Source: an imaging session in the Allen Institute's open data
# A still picture that does not fade: upper visual cortex in a mouse that barely acts on what it sees

A visual neuron is usually expected to answer when a picture appears and then lose interest. In this mouse, hundreds of neurons in primary visual cortex (V1) did otherwise. A grating stood on the screen for up to 40 seconds, and its own set of cells stayed active for as long as it stood. Some of these cells were first suppressed by the arrival of their favourite grating and needed seconds to reach full strength.

The mouse made little use of this nearly perfect signal. It missed five of every six changes it could have been paid for. Meanwhile its own small movements raised average cortical activity more than the changes did, and in the pauses between movements the circuit slipped into a rhythm of about four beats per second.

## The circuit and the experiment

Input from the eyes reaches V1 through the thalamus and arrives most densely in layer 4. Layer 2/3, above it, recombines that input and passes it to other cortical areas. Layer 1, at the surface, holds a sparse population of inhibitory neurons among long-range axons and the dendrites of deeper cells.

The mouse, a 16-week-old male, expressed the calcium indicator jGCaMP8s in neurons of all kinds, so excitatory and inhibitory cells are mixed here. The indicator was tethered to ribosomes, which keeps it largely in cell bodies (Grødem and colleagues, 2023). For one hour, 1,689 neurons were followed at eight depths in a patch of V1 400 µm wide, each about 9.5 times per second. The plane at 46 µm lies in layer 1. The others, from 84 to 313 µm, run from the top of layer 2/3 to roughly its border with layer 4. Activity is given as ΔF/F, the percentage rise of fluorescence above baseline.

The task was an early stage of change-detection training. A static grating stayed on the screen, typically for 9 s, and then turned by 90° with no blank in between. A lick within a second earned water, and an early lick postponed the change. There were 303 changes, 20 of them with free water, among four gratings, two vertical and two horizontal. The two of each pair are half a turn apart, which should leave the orientation alone and shift the bars. That reading, and the names vertical and horizontal, rest on the usual convention for this task, since the images were not available.

The mouse licked after 49 of 283 test changes (17%) and after 5 of 41 sham changes (12%), a difference well within chance. Its spontaneous licking predicts about 36 hits, so it may have reacted to a few changes, particularly in the first ten minutes. It ran for 12% of the hour.

## The picture holds for tens of seconds, and for the hour

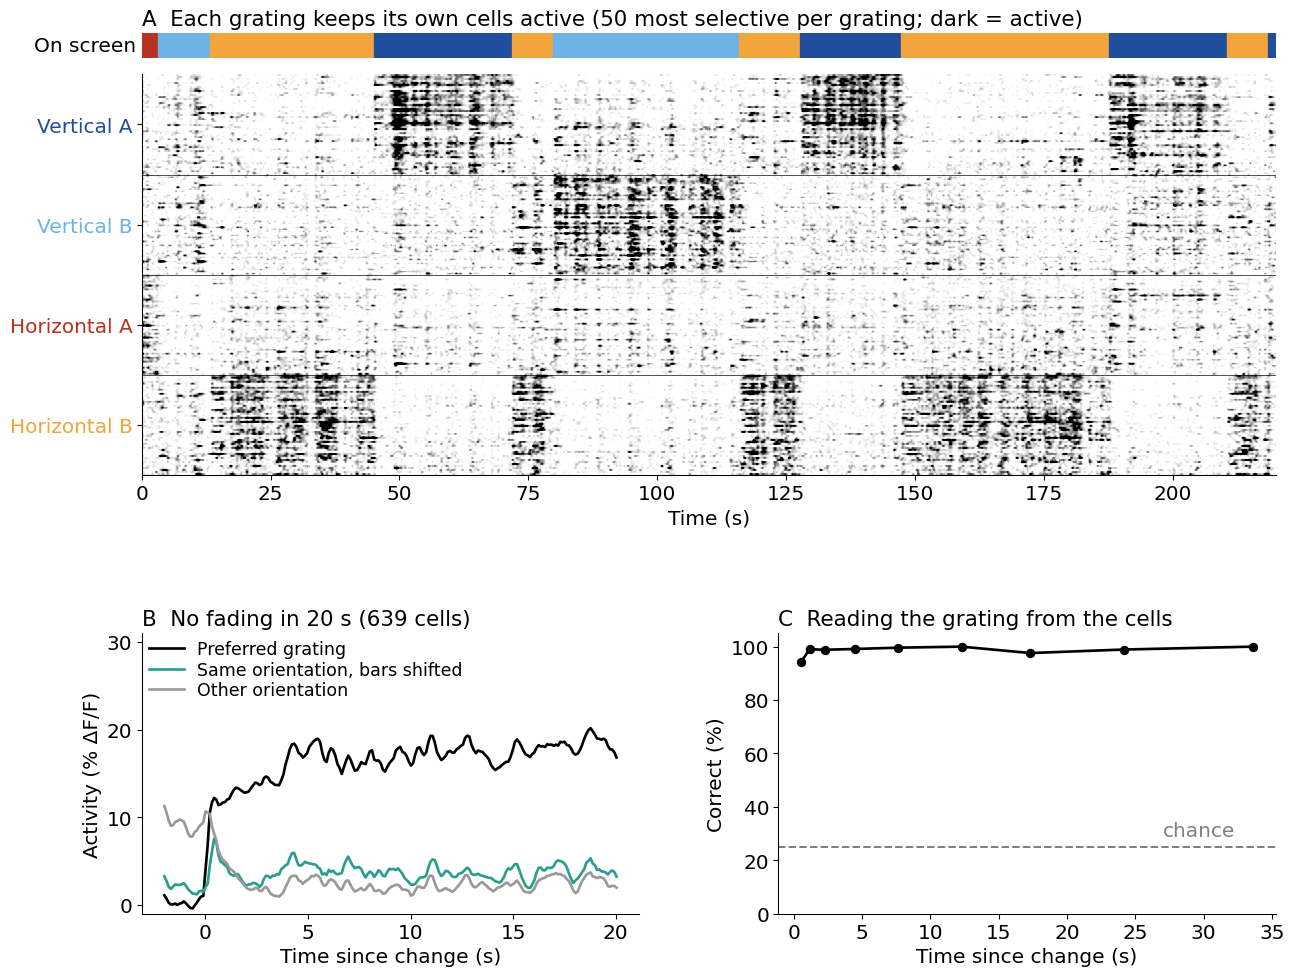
Each grating kept its own cells active (panel A). Between 2 and 6.5 s after a change, 92% of neurons still distinguished among the four gratings, against none when the labels were shuffled. The fraction stayed near 90% after allowing for running, shared activity or the glow of surrounding tissue. Many of these preferences were small, but in 639 cells (38%) the best grating stood at least 5% ΔF/F above the typical one.

These cells did not tire. During the 37 gratings that lasted over 20 s, they averaged 15% ΔF/F at 2–5 s and 18% at 15–20 s when their preferred grating was showing (panel B). The mouse prolonged such gratings by licking early, but the response also held, at 9% and 11%, in moments without licks or wheel movement. Firing inferred from the calcium signal likewise held level after an opening burst. Half a second of population activity identified the grating 99% of the time in held-out stretches of the session, where chance is 25%. Accuracy was the same beyond 20 s, and the same in running and stillness (panel C).

The hour changed little either, and focus drifted by at most about 2 µm. The differences between gratings measured 5.5, 5.6 and 5.2% ΔF/F in successive thirds of the session. A readout learned from the first ten minutes was 98% correct in the last ten, although licking had by then dropped sharply.

A likely basis, not tested here, is steady input from the thalamus, supported by local excitation among similarly tuned cells. Small eye movements may also keep refreshing the image on the retina. The eyes were not tracked in these data, so what holds steady is the response to a constant screen, which need not be a constant retinal image.

## Some cells announce the new grating and others wait

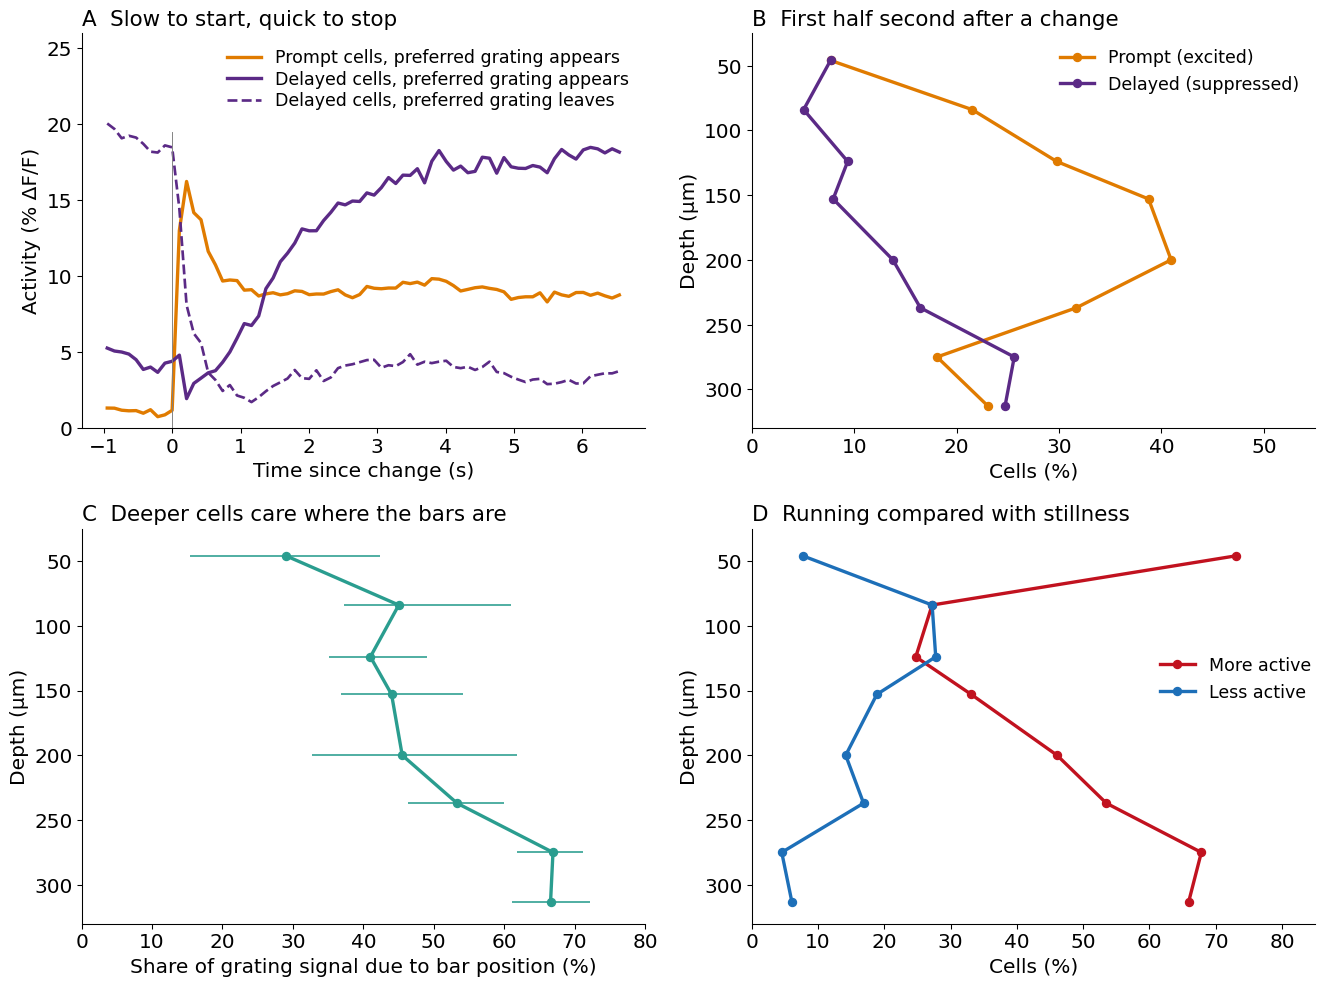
Below layer 1, a change produced a brief volley that peaked after about 0.1 s and was largest at 200 µm. On the 215 changes with no lick or reward nearby, 30% of cells were excited in the first half second and 14% were suppressed, partly through the loss of a preferred grating. Matched moments without a change yielded neither kind.

The two groups then crossed over (panel A, measured on trials not used to sort the cells). Given their preferred grating, the excited, prompt cells jumped to 16% ΔF/F within 0.2 s and settled at 9%. The suppressed cells were, as a group, delayed cells. They dipped even when their preferred grating arrived, about a quarter of them reliably so. They then took 1.7 s to climb halfway and ended at 18%, twice the level of the prompt cells. The climb was slow in both stillness and running, but took only half as long when the mouse licked. A sluggish indicator cannot readily explain it, because the same cells fell halfway within about 0.2 s when that grating left.

Delayed cells made up 8% of neurons at 84–153 µm and 25% at 275–313 µm (panel B). This gradient survived removal of background light, but it narrowed to 17% against 26% among strongly selective cells and was not clear in inferred firing, so it is less secure than the delay itself. Half of the strongly selective cells belonged to neither group, and the two may well be the ends of a continuum.

Only 48 cells, 3% of the total, were excited by changes to all four gratings. Their response fell from 21% ΔF/F in the first ten minutes to 13–15% thereafter, but no reliable decline remained once licking and movement were taken into account. They answered slightly more strongly when the previous grating had stood longer.

Other work has found that some V1 cells weaken during a prolonged stimulus while others strengthen, depending on their balance of inhibition from parvalbumin and somatostatin interneurons (Heintz and colleagues, 2022). A plausible guess here is that the opening volley recruits inhibition that holds the delayed cells down, and that they emerge as it wanes.

## Deeper cells care where the bars are

The difference between gratings can be split into a part due to orientation and a part due to bar position. Position accounted for 29% of the sustained signal in layer 1, 43% at 84–153 µm and 67% at 275–313 µm (panel C above). Two-thirds is the value expected if cells treat the four gratings as four unrelated pictures. The deepest cells thus showed no net tendency to group the two vertical gratings, or the two horizontal ones. The upper cells did.

The gradient was the same after background light was removed and in inferred firing. Deep cells were also more informative, despite their noisier signals. Fifty cells from any plane between 237 and 313 µm identified the grating 86–87% of the time, compared with 60% for fifty cells at 84 µm.

This fits the classical scheme in which cells near the thalamic input respond to light and dark at particular places, and later cells pool them to keep orientation while discarding position. Layer 2/3 neurons are known to vary continuously with depth in both structure and function (Weiler and colleagues, 2022). The pooling itself is an inference, as no connections were measured here.

## Running favours deep cells, and layer 1 stands apart

Running did not lift all depths alike (panel D above). With the same grating on screen and background light removed, 73% of layer 1 cells were more active in running than in stillness, and 8% were less active. Just beneath, at 84–124 µm, the cells split evenly, with 26% up and 28% down. From there excitation gained steadily with depth, reaching 67% up and 5% down at 275–313 µm. The tissue around the layer 1 cells barely brightened, and inferred firing showed the same profile.

The 52 layer 1 cells also saw the gratings in their own way. Only four were promptly excited by a change. Yet 38 had a sustained orientation preference, and 34 of those preferred horizontal. Deeper cells had a milder bias, 715 to 463. After a turn to horizontal, layer 1 activity rose slowly to a peak at about 2 s. The mouse ran and licked about equally under the two orientations, and the bias was present both in running and in stillness.

Layer 1 interneurons are known to give prolonged inhibition to the upper dendrites of pyramidal cells (Abs and colleagues, 2018, in auditory cortex). One guess is that running drives the whole column while also recruiting layer 1, whose inhibition cancels the gain in the neurons closest to it. This session shows only the profile that such a mechanism would produce.

## A small movement lifts most cells at once

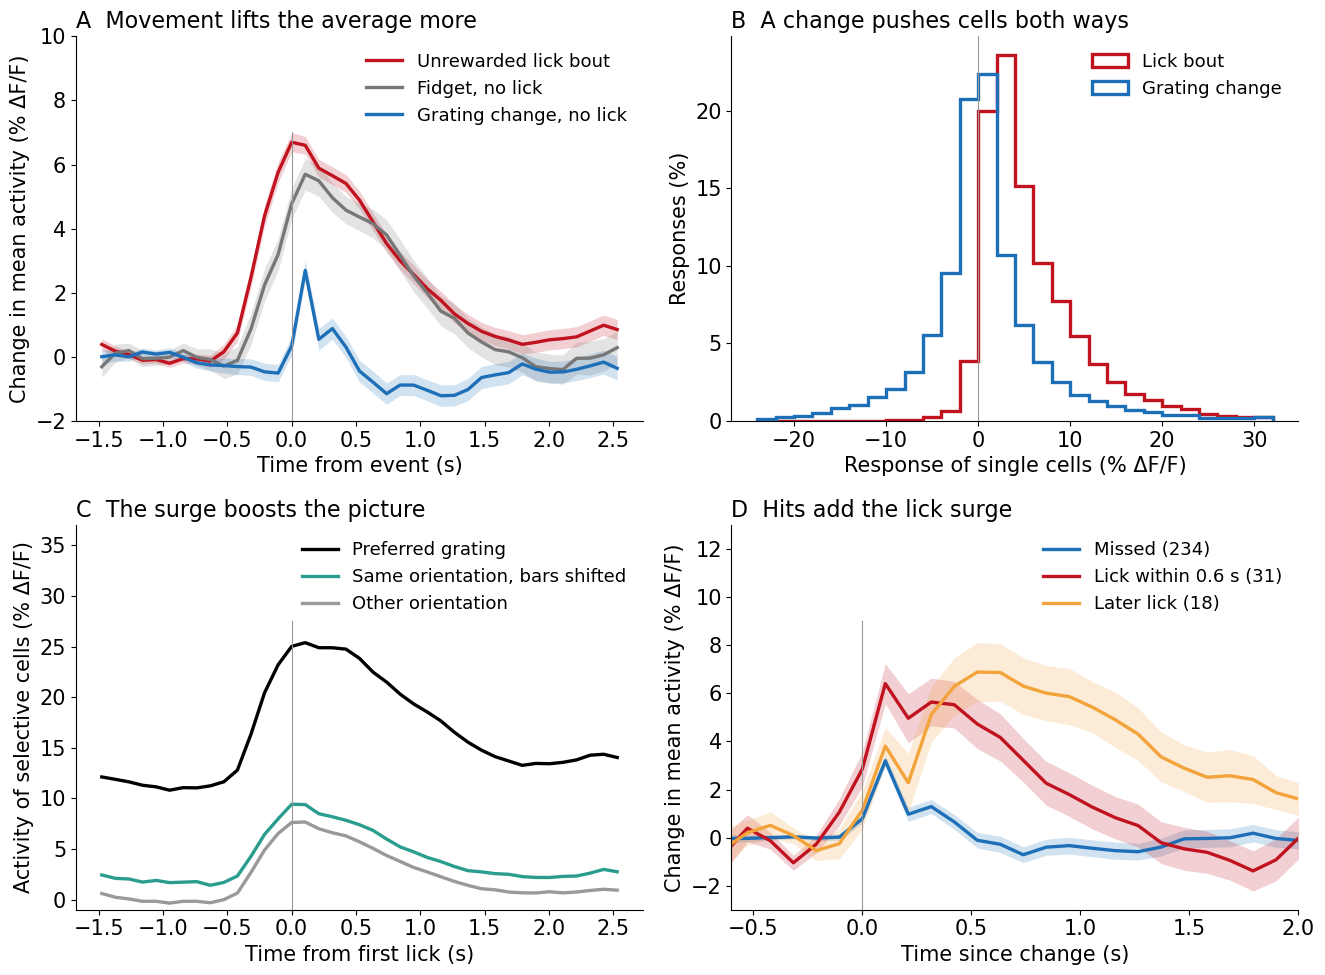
The mouse made 273 isolated, unrewarded lick bouts well away from any change, typically of just two licks. Each came, on average, with a surge across the column. Activity rose in 95% of cells, and in 71% even after all surrounding light was subtracted, when only 2% fell. At every depth the surge was half complete 0.21–0.25 s before the tongue reached the spout.

The population mean climbed by 6.8% ΔF/F from the lull before the lick, compared with 2.5% for a change without a lick (panel A). Cell by cell, however, a change was about as powerful as a lick, with a root-mean-square response of 8–9% ΔF/F for both. Any one change pushed nearly as many cells down as up, so its effects largely cancelled in the mean (panel B).

The surge was not specific to licking or to water. Seventy-eight brief fidgets on the wheel, with no lick, produced a similar surge in the same cells (correlation across cells, 0.89). Rewarded licks produced one only about a tenth larger than unrewarded licks. By contrast, a cell's lick response said nothing about its change response (correlation −0.06), although each was highly repeatable.

The surge also strengthened the picture. Selective cells gained 12.6% ΔF/F when their preferred grating was on screen and 6.5% under the other orientation (panel C). A large shift of gaze should have favoured cells tuned to the same orientation with shifted bars, but under that grating the gain was only 6.4%. Brain motion is also a poor explanation, as it should brighten some cells and dim others.

Movement is widely known to raise activity in mouse V1. The probable cause here is a brief arousal that accompanies each action and raises both the background drive and the gain of thalamus and cortex. Without pupil or face measurements, arousal cannot be separated from a motor signal.

## Missed changes were seen by V1

The population registered 99% of the 234 missed changes, using a held-out readout that gave false alarms at 1% of other moments. Hits depended instead on whether the animal was already inclined to lick. It caught 44 of 151 changes that came within 10 s of an earlier lick, and only 5 of the other 132. It caught 41 of 130 changes that came while the wheel was at rest, 8 of 153 that came while it was moving, and none of the 43 that came during running, when spontaneous licks all but stopped too. V1 registered all the changes that came during running.

At first sight, hits had an early response twice as large as misses, averaging 4.9 against 2.3% ΔF/F over roughly the first quarter second. But the surge begins before the lick, so on fast hits it overlaps the visual response (panel D above). On the 18 hits with licks later than 0.6 s, the early response was 3.0%, not distinguishable from misses, and the surge followed as a separate hump. So few trials cannot exclude a small sensory advantage. Still, the main limit at this stage probably lies beyond these cells, in the motivation to lick or in the link from change to action.

## In stillness the circuit beats at about 4 Hz

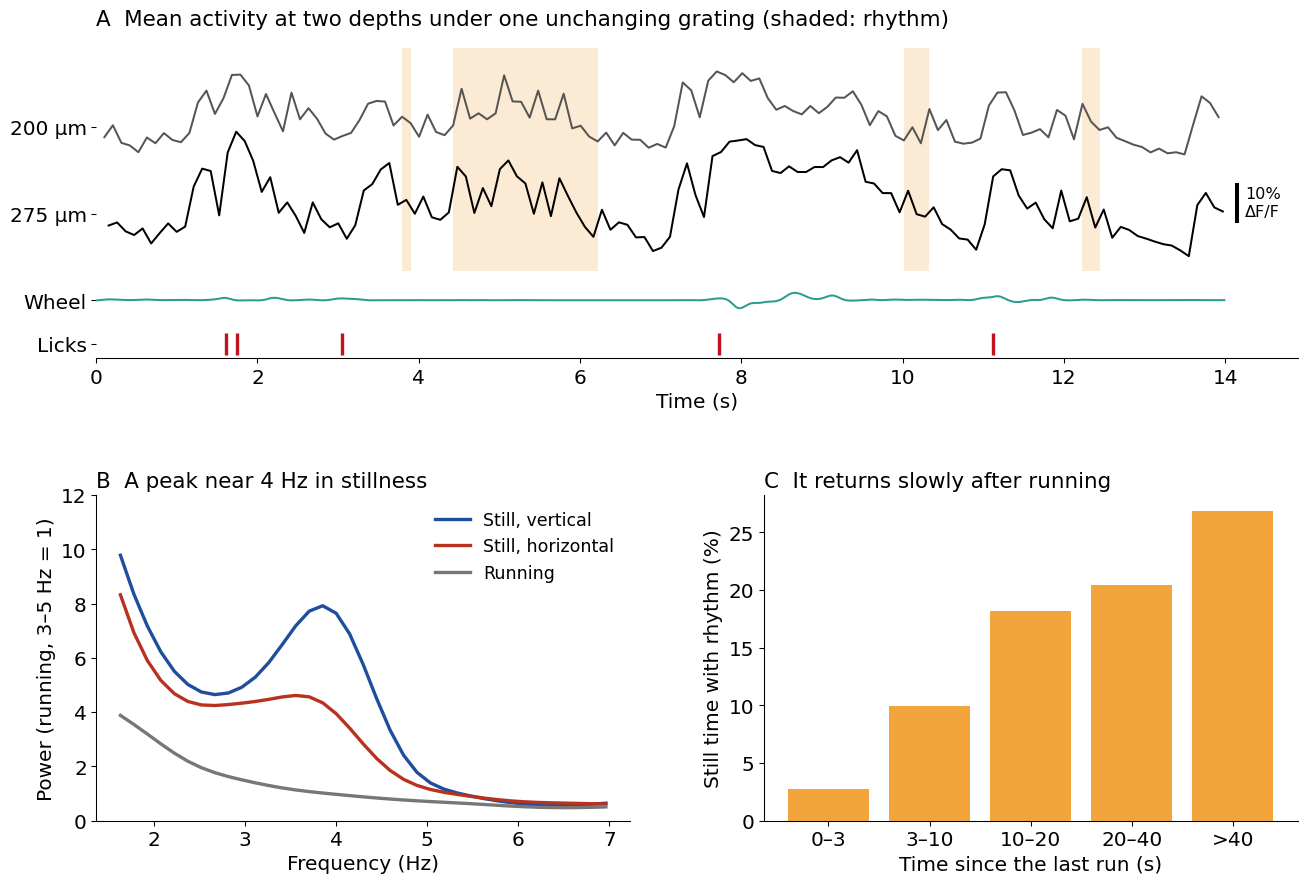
Between movements, population activity sank and often broke into short trains of synchronous beats (panel A). They appeared together in separate planes. A typical episode lasted half a second, and the longest 2.6 s. Because the planes were scanned in turn, together they sampled fast enough to place the peak at 3.7 Hz. Power at 3–5 Hz was four times greater in stillness than in running (panel B), and three times greater with background light removed.

The rhythm filled 23% of still time, counting only amplitudes reached in 1% of running time; trains of about three beats or more filled 12%. A lick bout interrupted it briefly: its prevalence fell from 23% to 3% and was back at 20% within two seconds. Sustained running had a much longer after-effect. The rhythm occupied 3% of still time in the first 3 s after such a run, 10% at 3–10 s and 27% beyond 40 s (panel C). A mouse that has just stopped therefore has a different cortex from one that has long been at rest.

Unexpectedly, the rhythm depended on the picture. It filled 32% of still time under vertical gratings and 16% under horizontal ones. The difference held for both bar positions and both halves of the session, and the mouse was still for the same share of time under each. The rhythm was almost absent with no grating on screen, though only 24 s of such stillness were available. It did not erase the picture, which could be read with 99% accuracy during the beats.

Two results argue against a simple switch of the whole network by vertical bars. The extra fast fluctuation lay mainly in vertical-preferring cells, whose power rose 3.4-fold under vertical gratings, while that of horizontal-preferring cells did not change. Nor was it confined to the rhythm. Even in running, the vertical-preferring cells showed a 2.7-fold excess, and the whole population showed the same 1.5-fold excess as in stillness. Small sideways eye movements, which displace vertical bars but slide along horizontal ones, could contribute.

A 3–5 Hz rhythm is known in V1 of awake mice. It can be evoked by visual stimuli and reduces the responsiveness of neurons (Einstein and colleagues, 2017), and it has been tied to the loop between thalamus and cortex (Nestvogel and McCormick, 2022). The beats seen here are probably that rhythm. A reasonable guess is that steady visual drive sets the loop ringing when arousal is low, and that the slow recovery after running reflects the decay of arousal.

## What this session suggests

In this one patch of one mouse, the identity of the grating lay in which cells were active, and that pattern survived long viewing, running, licking and the rhythm. The overall level and timing of activity followed the animal's state, often more than they followed the screen. Both the grating and its changes were already easy to read from V1 while the mouse barely acted on them. Whether training alters the delayed cells, the layer 1 bias or the rhythm is something a single session cannot show.

